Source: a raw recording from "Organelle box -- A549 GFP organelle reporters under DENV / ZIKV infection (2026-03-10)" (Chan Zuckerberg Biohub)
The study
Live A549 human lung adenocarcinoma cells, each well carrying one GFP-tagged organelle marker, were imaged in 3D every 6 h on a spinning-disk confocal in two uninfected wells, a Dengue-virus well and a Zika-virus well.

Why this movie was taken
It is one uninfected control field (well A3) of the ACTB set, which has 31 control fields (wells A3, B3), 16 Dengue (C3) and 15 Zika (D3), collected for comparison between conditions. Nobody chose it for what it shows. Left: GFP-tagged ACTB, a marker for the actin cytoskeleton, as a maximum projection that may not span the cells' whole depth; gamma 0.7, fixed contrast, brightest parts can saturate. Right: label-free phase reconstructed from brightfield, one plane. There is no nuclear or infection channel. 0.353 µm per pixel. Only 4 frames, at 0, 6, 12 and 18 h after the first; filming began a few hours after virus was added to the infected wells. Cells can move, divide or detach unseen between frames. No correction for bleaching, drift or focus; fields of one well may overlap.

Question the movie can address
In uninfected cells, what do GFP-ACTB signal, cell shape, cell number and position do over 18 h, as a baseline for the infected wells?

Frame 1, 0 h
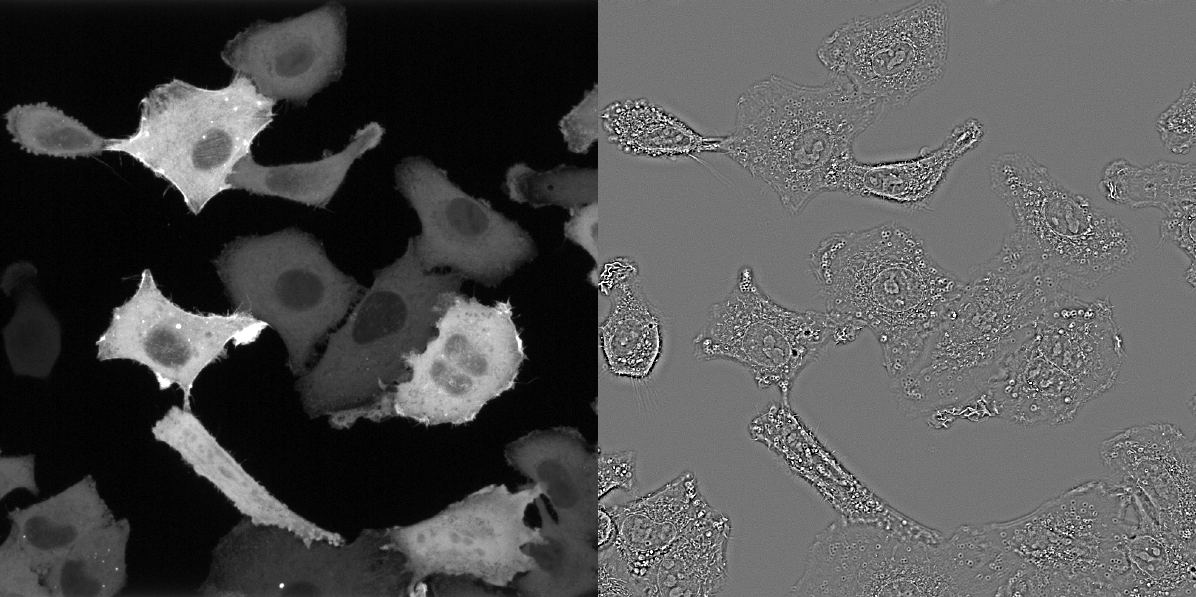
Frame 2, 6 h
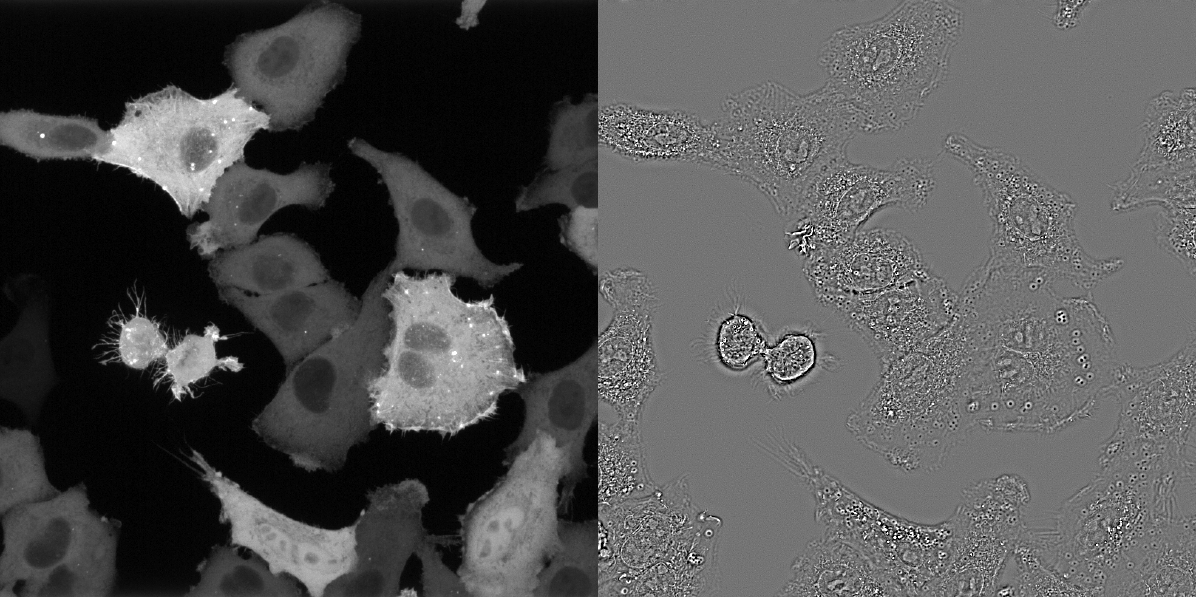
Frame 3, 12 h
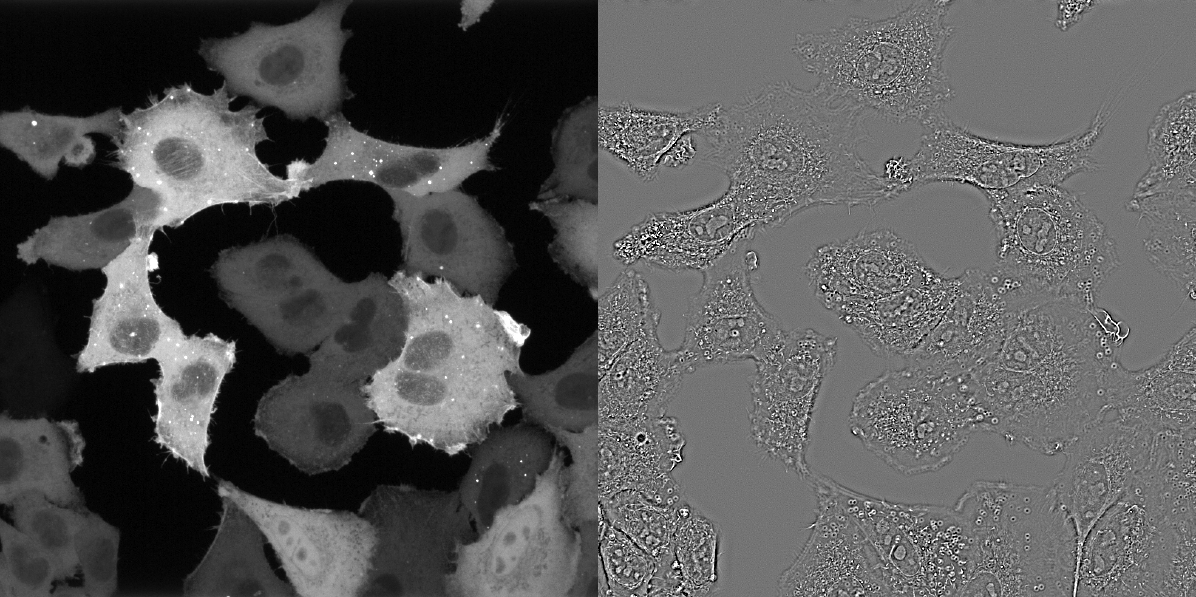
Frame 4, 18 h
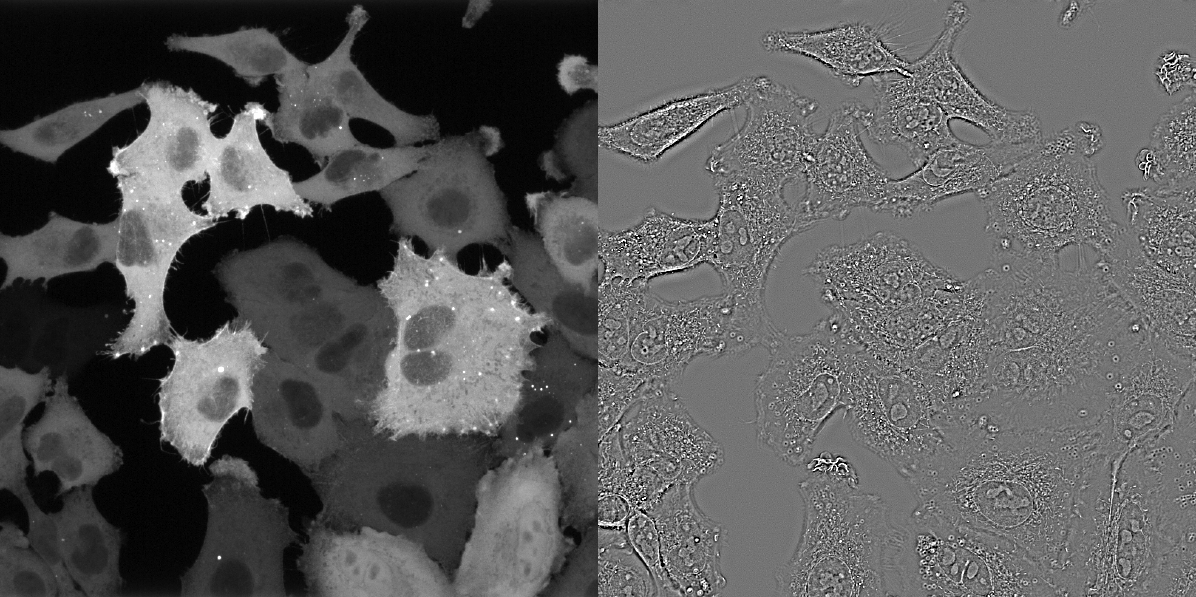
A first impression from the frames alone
A post-division border that appears and then vanishes: possible late cytokinesis failure with a micronucleus-like body. At 0 h one dim cell with one oval nucleus occupies this place. At 6 h two flat cells with smaller nuclei are separated by a thin, gapped cleft. At 12 and 18 h the two nuclei lie in what looks like one cytoplasm with no resolvable border, although clefts against other neighbours can still be seen. A small dark body lies beside one nucleus at 12 h, and small dark bodies again lie beside the upper nucleus at 18 h. Lagging chromatin is known from other work to delay abscission or cause furrow regression, so a micronucleus and a lost border in the same cell would fit together. That link is inference. Tight, overlapping contact between cells of equal marker level could also hide the border in a projection. If real, it shows how binucleate cells arise in the uninfected baseline, which matters when virus-induced fusion or binucleation is scored.

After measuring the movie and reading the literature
Lost border between sister cells is probably hidden
Two probable sister cells seem to merge in the actin-marker image between 6 and 12 hours, but the label-free image still shows pieces of a line between them, so they have more likely pressed together or overlapped than become one cell with two nuclei.

What cannot be tested comes first. There are no z-planes, no membrane or DNA channel and no frames between 6 and 12 h, so this one pair cannot be proved to be one cell or two.

A dim cell with one nucleus at 0 h is replaced at 6 h by two cells with smaller nuclei and a gapped cleft [1, 21]. That they are sisters is inferred. By 12 h the cleft has gone from GFP: valley scores fall from about 0.47 to 0.02 or less, within the range of random cytoplasm, and 0 of 6 segments pass at 12 and 18 h [20]. The first reader saw something real.

A lost GFP gap does not mean a lost membrane. GFP-actin fills the cytoplasm, and the border it shows is an empty gap. At 6 h the middle of the border already has no GFP valley, although phase shows a strong line. The border with a different neighbour is invisible in GFP in 2 of 5 segment tests [20]. The projection alone could therefore produce the apparent merger if the edges close or overlap, especially as both sides have similar brightness [21].

Phase, which is a single plane, is the more direct test. Along the whole interface, ridges cover 73% of the length at 12 h (P 0.015) and 47% at 18 h (P 0.044), against 480 corridors that include real borders. The known neighbour border gives 67% and 53%, and a single cell at 0 h gives 3-20% [37]. At 18 h the two strongest ridges in the cluster lie on the interface [22].

Several results go the other way. Peak height does not beat the null at 12 or 18 h. At 12 h, corridors shifted into the lower cell still give 42-56%, so that signal is poorly localised [37]. Only 3 of 6 short segments pass. Phase misses 2 of 5 segments of the known border, and no clear border is found between the neighbour's own two presumed daughters [20]. Partial opening is not excluded.

The small dark body is real, about 20 um2 at 12 h, with a curved phase outline at 18 h [21, 28]. A micronucleus or nuclear lobe would both fit, and a link to division is untested.

In 1 of 5 other movies a control pair seems to lose its GFP border, with no clear phase line either [12, 27]; in another, a pair kept it [16, 23].

No paper accompanies the record [2, 31, 36]. The nearest known result is the misreading of adjacent cells as binucleate [29]; re-fusion of daughters after hours is also known, in treated cells [34, 35]. In this field, a GFP-ACTB projection alone would not be enough to score binucleation. Two cells with a hidden border: about 75%.

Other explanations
1. Late cytokinesis failure or re-fusion (about 18%, including partial opening with membrane remnants). For: no GFP valley over the interface at 12 and 18 h; nuclei stay close; micronucleus-like body; 18 h phase line is broken. Against: GFP absence also occurs at borders between different cells [20]; phase ridges on the interface at both times [37].
2. The 6 h pair is not from a division of the 0 h cell (about 7%). For: mitosis unseen. Against: same place and outline, smaller nuclei [21], no spare neighbour nearby [14].
3. Dark body is a nuclear lobe or vacuole, not a micronucleus. Open: no DNA channel. The 18 h phase outline favours a nuclear body or lobe [28], without showing DNA or separation.
4. Focus loss hides the border. Not favoured by eye: nuclei and other clefts stay sharp in the same frames [9]; not measured.

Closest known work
Nearest: PMC11755469 (opened, passages). Same: two neighbouring mononucleate adherent cells misread as one binucleate cell when the stain does not show the boundary. Differs: fixed lens epithelial cells, DAPI alone, micronucleus assay. Left as new: only that a live GFP-actin projection gives the same ambiguity here.
PMC4891019 (opened, passages). Same: daughters re-fuse about 3-7 h after division, including cancer-derived LC-HK2 cells. Differs: chrysotile-treated, fusion seen directly.
PMC5355243 (opened, passages). Same: bridge regression gives binucleate cells; untreated HBEC 0.92% of divisions. Differs: asbestos study followed live with many frames.
PMC5438690 (opened, passages). Same: cytokinesis failure gives binucleate cells. Differs: spheroids.
PMC8699595 (abstract only). Lagging chromatin delays abscission; background for the first reader's claim only.

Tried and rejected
- Least-cost path tracing [15]: rejected; GFP paths ran outside the cells and whole-interface nulls were small.
- 'GFP on phase-line' values [20]: not used; flanks fell on nuclei or edges.
- Nucleus-to-nucleus profiles [10]: kept only for the 6 h gap.
- Joint GFP and phase ridges [18]: found the 6 h sister cleft and the neighbour border, none on the sister interface at 12 or 18 h (against persistence in GFP).
- Binucleate control [22]: no ridge above 3, but only a small eroded area of a brighter cell was searched, so it carries little weight.
- 18 h corridors shifted 15 and 25 px up [37]: not measurable, too close to the cell edge.
- Nuclear areas at 12-18 h [21]: threshold-unstable, not used.
- Counting all pairs across movies: not attempted; 6 h steps do not give reliable identities.

